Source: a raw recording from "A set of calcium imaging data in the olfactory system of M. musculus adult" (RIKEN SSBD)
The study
In vivo two-photon GCaMP imaging at several levels of the adult mouse olfactory system, comparing activity during nasal airflow and during odors at several dilutions.

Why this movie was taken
It is one airflow trial of many recordings; a listed companion uses amyl acetate 1:2000. The field is olfactory bulb glomeruli, with signal inferred to come from mitral/tufted cell dendrites. GCaMP (variant and mouse line not recorded) brightens when calcium rises. Artificial sniffing runs at one cycle per 0.6 s (inferred). The stimulus is an increase in nasal airflow, rates unknown; its time is not recorded, and onset near 43 s is only inferred from sampled trials of the series. Both panels show the same 461 x 24 µm strip. Top: gray fluorescence, lightly smoothed. Bottom: dF/F against the 36-41 s mean, 4 µm blur: black no change, red +30%, yellow +80%, white +150% or more, blue -25%, cyan -50%. 271 frames, 0.103 s apart, each the mean of 3 scans, cover 36.0-63.9 s of a 70 s recording. There is no motion or bleaching correction, so shifts can mimic signal changes. It may be uneventful.

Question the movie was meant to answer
Does calcium signal in this glomerular strip change when nasal airflow is increased, and if so where, when and in which direction?

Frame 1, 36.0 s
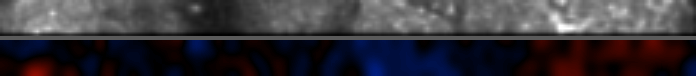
The olfactory bulb strip probably crosses several glomeruli, the neuropil balls where axons of olfactory sensory neurons sharing one receptor type contact the apical tufts of mitral and tufted cells. Patches of granular GCaMP-bearing neuropil, probably these dendritic tufts, are separated by dim gaps that could be glomerular borders or blood vessels; the brightest, branching spot may be a thick dendrite or a densely labelled process, and its resting brightness reflects indicator amount as well as calcium.

In other work, sensory axons release glutamate onto the tufts, and calcium enters through glutamate receptors and voltage-gated channels, while periglomerular and short-axon cells restrain both axon terminals and tufts. Many sensory neurons also respond to air pressure, so stronger airflow alone can drive glomeruli, and recruited inhibition could silence others. The experiment asks which effect wins in each glomerulus.

The tissue is now in its baseline state under presumed regular artificial sniffing, before the inferred airflow step. Calcium signal sits slightly below its baseline mean in the granular patch that lies between the plainer central neuropil and the bright process, and modestly above it around the brightest processes and their neighbours. These weak, opposite deviations may be sniff-linked or spontaneous activity, but noise or a small tissue shift could produce them, so a single frame shows no response.

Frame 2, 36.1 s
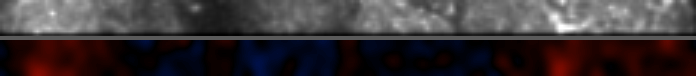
The glomerular strip stays in its resting state, with only weak signal fluctuations and no sign of a coordinated response. The granular patch that sat slightly below its mean has returned almost to baseline, while a mild dip now shows in the neighbouring, dimmer central neuropil. At the end of the strip farthest from the bright branching process, a broader patch of neuropil has risen modestly, by about 7% over its mean and across its whole extent. Around the bright process itself, the calcium signal stays modestly raised for a second frame.

This interval is about one-sixth of the presumed sniff cycle, so the start of a sniff-locked calcium pulse would look like the rise in the end patch: all tufts of one glomerulus share the same sensory input and should brighten together. Noise or slight tissue movement is still possible after one step, and only repetition at the sniff rhythm would decide. The brief dip gives no evidence of sustained inhibition, and the steady elevation around the bright process shows no sign yet of following the sniff.

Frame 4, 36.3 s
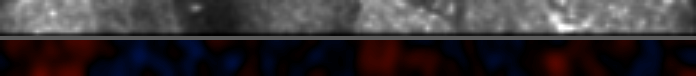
The glomerular strip remains at rest, with no coordinated response. In the neuropil patch at the end farthest from the bright branching process, the calcium signal strengthens to about 9% above its mean and then eases back to about 5%, all within about 0.2 s. The rise fills that patch and stops near its dim border, as expected if tufts sharing one glomerulus receive common input from a sniff. The decline is quick but within reach of a fast GCaMP: GCaMP6f has a reported decay time near 150 ms in cortical neurons and does follow single sniffs in mitral and tufted cells (PMC7378796), so timing alone does not favour noise or a focus shift.

The granular patch between the central neuropil and the bright process now sits modestly above baseline, rising about one frame behind the end patch, while the dip in the dimmer central neuropil has largely faded, again arguing against sustained inhibition there.

Around the bright process the elevation has shrunk to a spot on a sharp, bright edge, where slight movement easily mimics a calcium change.

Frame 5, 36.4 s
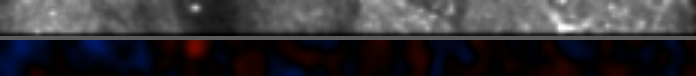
The glomeruli remain in their resting state, and the end patch farthest from the bright branching process has swung from about 5% above its mean to about 2% below it in one 0.1 s step. The step is small, and it continues the decline from a peak about 0.2 s earlier, so it fits the falling side of one sniff-linked calcium pulse in mitral and tufted tufts. A fast GCaMP can follow this; noise or slight tissue movement remains possible until the swing repeats.

The clearest rise is in a tiny bright structure within the dim gap, possibly a dendrite or other process cut in cross-section. It has gone from slightly below baseline to clearly above. A brief calcium influx could do this, but the structure also looks rounder and sharper than before, so it has probably moved within the focal plane; against so dim a background, a small shift gives a large fractional change.

The elevations in the granular patch and at the bright process have mostly faded, so neither shows sustained activity.

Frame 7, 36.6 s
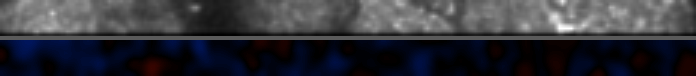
The glomeruli are still at rest, but the end patch farthest from the bright process is now in a trough, about 4-6% below its mean, while the granular patch dips by only 2-3% and the other neuropil stays within its noise. The fall is therefore not shared by the whole strip, as a focus shift from breathing or heartbeat would tend to make it. Tufts in the end patch peaked about 0.4 s ago and reached their lowest level about 0.3 s after that peak, which is half of a 0.6 s cycle. This is the expected calcium trough between presumed sniffs, when sensory axons release less glutamate; it should recur about every 0.6 s.

The end patch has stayed low for three frames, which fits a smooth cycle better than frame-to-frame noise. The tiny process in the dim gap has dropped from clearly above baseline to slightly below within 0.2 s while becoming dimmer and flatter, which strengthens the case for movement over calcium influx. A small rise in the dimmer neuropil beside the end patch is new, and too brief to call activity.

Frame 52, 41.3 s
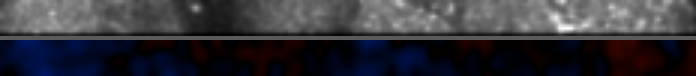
The glomeruli are still resting, with no lasting rise or strip-wide bleaching, but rest here is rhythmic. In the end patch the calcium signal rises and falls about every 0.6 s through all eight cycles of these five seconds, by roughly 5% either side of its mean and evenly across the patch, ending at its border. Tufts of one glomerulus are therefore probably being driven by each presumed sniff, through pressure-sensitive sensory axons or residual odor, even before the inferred airflow step. The granular patch follows at less than half that size and almost in step, and the tissue between it and the bright process swings very weakly in the opposite phase. The neuropil around the bright process drifts slowly up and down over seconds without following the sniffs.

Movement at the sniff rhythm is only about 0.1 µm sideways, and neither the sharp-edged bright process nor the tiny process in the dim gap brightens with it, so motion is an unlikely cause. In the granular patch the rhythm is interrupted by a mildly low half second near 41 s, ending sharply at the dim border, while the adjacent central neuropil is level or slightly raised; less excitatory input or local inhibition in one glomerulus could explain this.

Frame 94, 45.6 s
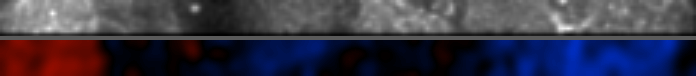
The glomeruli have left rest and respond in opposite directions, as expected if airflow rose near the inferred 43 s. Tufts in the end patch switch on at about 43.8 s: their GCaMP signal climbs to roughly 60% above baseline by 44.1 s, just when the resting rhythm would have peaked, so the stimulus enlarges the sniff cycle without resetting it. Peaks follow at about 60, 42 and then 26%, while the level between them sinks from about 37 to 13%, so calcium or excitation carried over from sniff to sniff is shrinking. The granular patch starts one frame later, peaks near 20% and is back near baseline by 45.6 s. Pressure-sensitive sensory axons probably release glutamate in step with the air. A faint simultaneous rise next to the end patch may be stray light from it.

Around the bright process calcium signal sinks from about 44.0 s to 13% below baseline, and the central neuropil and the tissue beside the granular patch follow to 6-8% below, a few tenths of a second later. Recruited periglomerular and short-axon cells could be suppressing them. Weaker sensory drive is at least as likely: in other work, suppressed mitral and tufted calcium nearly always came with less glutamate input (PMC8059884). Processes keep their place to within about 0.1 µm, so sideways movement does not explain it.

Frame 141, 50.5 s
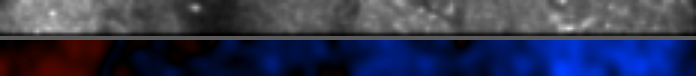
The end glomerulus is still driven on each presumed sniff, and its pulse has kept its size while the raised floor beneath it has gone. Between sniffs its tufts now fall to baseline or just below, where they stood more than 10% above at 45.6 s; each sniff then lifts GCaMP signal by about 17 percentage points in 0.3 s, much as it did at 45.2 s and clearly more than the roughly 11 points at rest. The lower peaks, about 15% above baseline, therefore come mainly from loss of the sustained part. Tonic drive may have adapted in the receptor neurons, or local inhibition may now clear calcium better between sniffs, unless the airflow has already been reduced. The granular patch again follows weakly in step, more strongly near 47 s, then dips below baseline.

The tissue around the bright process has sunk further, from about 13 to 18% below baseline, and stays low through every phase. This suggests a tonic loss of excitation or lasting inhibition rather than a brief inhibitory pulse on each sniff. Its fixed layout argues against sideways movement, but local bleaching or a slow focus drift could contribute.

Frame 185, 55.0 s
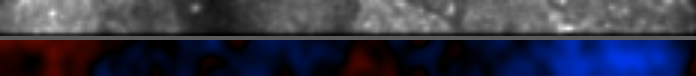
The end glomerulus has settled into a steady sniff-locked response. Its tufts go from near baseline to roughly a sixth above in about 0.2 s, then decline more slowly, and every pulse since 50.5 s has peaked at 12-18%. Whatever removed the earlier sustained response has levelled off. The pulse fills the patch and stops at its border, while the sharp-edged bright process and the tiny process in the dim gap do not brighten in rhythm, so breathing-related focus shifts are unlikely to produce it.

The granular patch has partly recovered: it now rises weakly across most of its area about one frame after the end glomerulus peaks, a lag that averages near 0.06 s over these sniffs. Slightly later or weaker sensory input could explain it.

Around the bright process, calcium signal reached its lowest level, about a fifth below baseline, between 51 and 53 s and is still about 17% below through the cycle, while the tissue between it and the granular patch has moved back toward baseline. This spatial difference argues against uniform bleaching and fits lasting local inhibition or lost excitation, although local focus drift remains possible.

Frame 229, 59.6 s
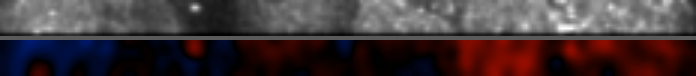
The glomerular pattern has reversed, as expected if airflow was stepped back down, probably close to 56 s. The end glomerulus gives its last large pulse at 55.4 s and a small one at 56.0 s, then drops to about 10% below baseline. It keeps a small sniff rhythm there, rising about 7 points per cycle, less than at rest, so sensory drive has fallen, perhaps with lingering adaptation or inhibition.

The tissue between the granular patch and the bright process switches the other way within the same few tenths of a second. It was slightly below baseline, climbs from 56.2 s to about 15-20% above by 57.5 s, and still holds about 15% at every phase, ending at a sharp border. Around the bright process, signal recovers more slowly, from about 13% below at 56.2 s to 4% below by 58.2 s, and then steps above baseline within about 0.2 s near 59.4 s. The border and the different timing suggest two glomeruli. Release from inhibition with rebound firing of mitral and tufted cells could explain both, as could renewed sensory input. The central neuropil has also crossed from below to slightly above baseline.

The recovery rules out bleaching as the main cause of the earlier suppression. Dendrites in the risen tissue stand out more crisply, as active processes would, though a small focus shift may contribute.

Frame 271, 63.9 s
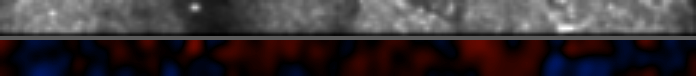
The glomeruli are settling back toward rest, as expected several seconds after the inferred airflow decrease. Around the bright process, the rise of 59.5 s fades to baseline within about a second, but another of similar size comes at 62.6-63.4 s before the signal slips slightly below baseline. This tissue made slow swings nearly as large before the response, so a return to spontaneous fluctuation fits better than a single rebound after release from inhibition. The neighbouring glomerulus stays elevated, but its rise has weakened from about 15% to under 10% by the end, so its mitral and tufted cells are probably recovering more slowly. The central neuropil, suppressed earlier, has risen to about 7% above baseline before easing back, a second, weaker late rise.

The end glomerulus still swings on each sniff, from about a tenth below baseline up to baseline, so its floor remains low while the pulse grows back toward resting size. The elevated glomerulus peaks as the end one dips. The same weak antiphase was present at rest, and the tiny process in the dim gap does not follow the rhythm over these seconds, so different sniff phases or local inhibition explain it better than a rhythmic focus shift.

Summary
Each glomerulus gathers sensory axons sharing one receptor type, which excite mitral and tufted cell tufts while local interneurons restrain them. From 36 to 43.7 s the glomeruli rested, but the end glomerulus already followed each presumed sniff, every 0.6 s and about 5% either side of its mean, with the granular patch weakly in step. At 43.8 s the end glomerulus was strongly driven, its GCaMP signal peaking near 60%; over four sniffs the sustained part vanished, leaving pulses of about 15% until 55.4 s. The granular patch followed weakly. Around the bright process, signal fell from about 44.0 s, was lowest near 51-53 s at about a fifth below, and was almost back by 58 s. Near 56.2 s the end glomerulus dropped about 10% below baseline while the tissue between the granular patch and bright process rose to 15-20% above, fading to under 10% by 63.9 s. The later rise around the bright process recurred near 62.7 s and resembles its resting swings, so it is weak evidence of rebound.

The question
Partly. Calcium signal changes, in opposite directions by place. From 43.8 to about 56 s the end glomerulus rises, first strongly and then in sniff-timed pulses; the granular patch rises weakly; tissue around the bright process falls by about a fifth, and the central neuropil and the tissue beside the granular patch by 5-8%. Abrupt onset and recovery exclude progressive bleaching as the main cause. The tiny process in the dim gap shows no lasting change and the layout shifts by less than half a micrometre, so movement is a poor explanation, though a slow local focus drift cannot be excluded. In the amyl acetate trial of what appears to be the same strip, the tissue around the bright process is strongly excited instead, so the suppression is not a fixed property of this spot. The link to airflow rests on timing: the step is inferred, its end is unrecorded, and this is one trial.

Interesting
1. Suppression around the bright process goes two-thirds of the way in about 1.5 s, deepens for five to six seconds more, and mostly lifts over about two seconds after 56 s. Lasting inhibition by periglomerular or short-axon cells could build this way, as could lost excitation; imaging of glutamate and calcium in the same glomeruli during odors favours lost excitation (PMC8059884). The time course is fairly certain, the cause is not. Test: image glutamate on the tufts together with calcium, beside a calcium-insensitive marker, then block GABA receptors locally.

2. The end glomerulus loses its sustained response within about 2.5 s, while the rise on each sniff stays near 17 percentage points, against about 11 at rest and 7 soon after offset. Adaptation therefore acts mainly on the carried-over part. Receptor-neuron adaptation is plausible, since habituation to odor is largely peripheral in other work (PMC4585128); stronger local inhibition between sniffs is an alternative. The pattern is clear in this trial; confidence in the cause is low. Test: image sensory axon calcium and glutamate release, with and without GABA-B blockers.

3. The tissue between the granular patch and bright process rises within tenths of a second of the end glomerulus losing its drive, at about 56.2 s, and outlasts it by more than seven seconds. Its sharp borders suggest a separate glomerulus with an off response; after amyl acetate the central neuropil shows a similar late rise instead. Confidence is moderate for the event, low for the mechanism. Test: vary step duration, log airflow, and map glomerular borders.

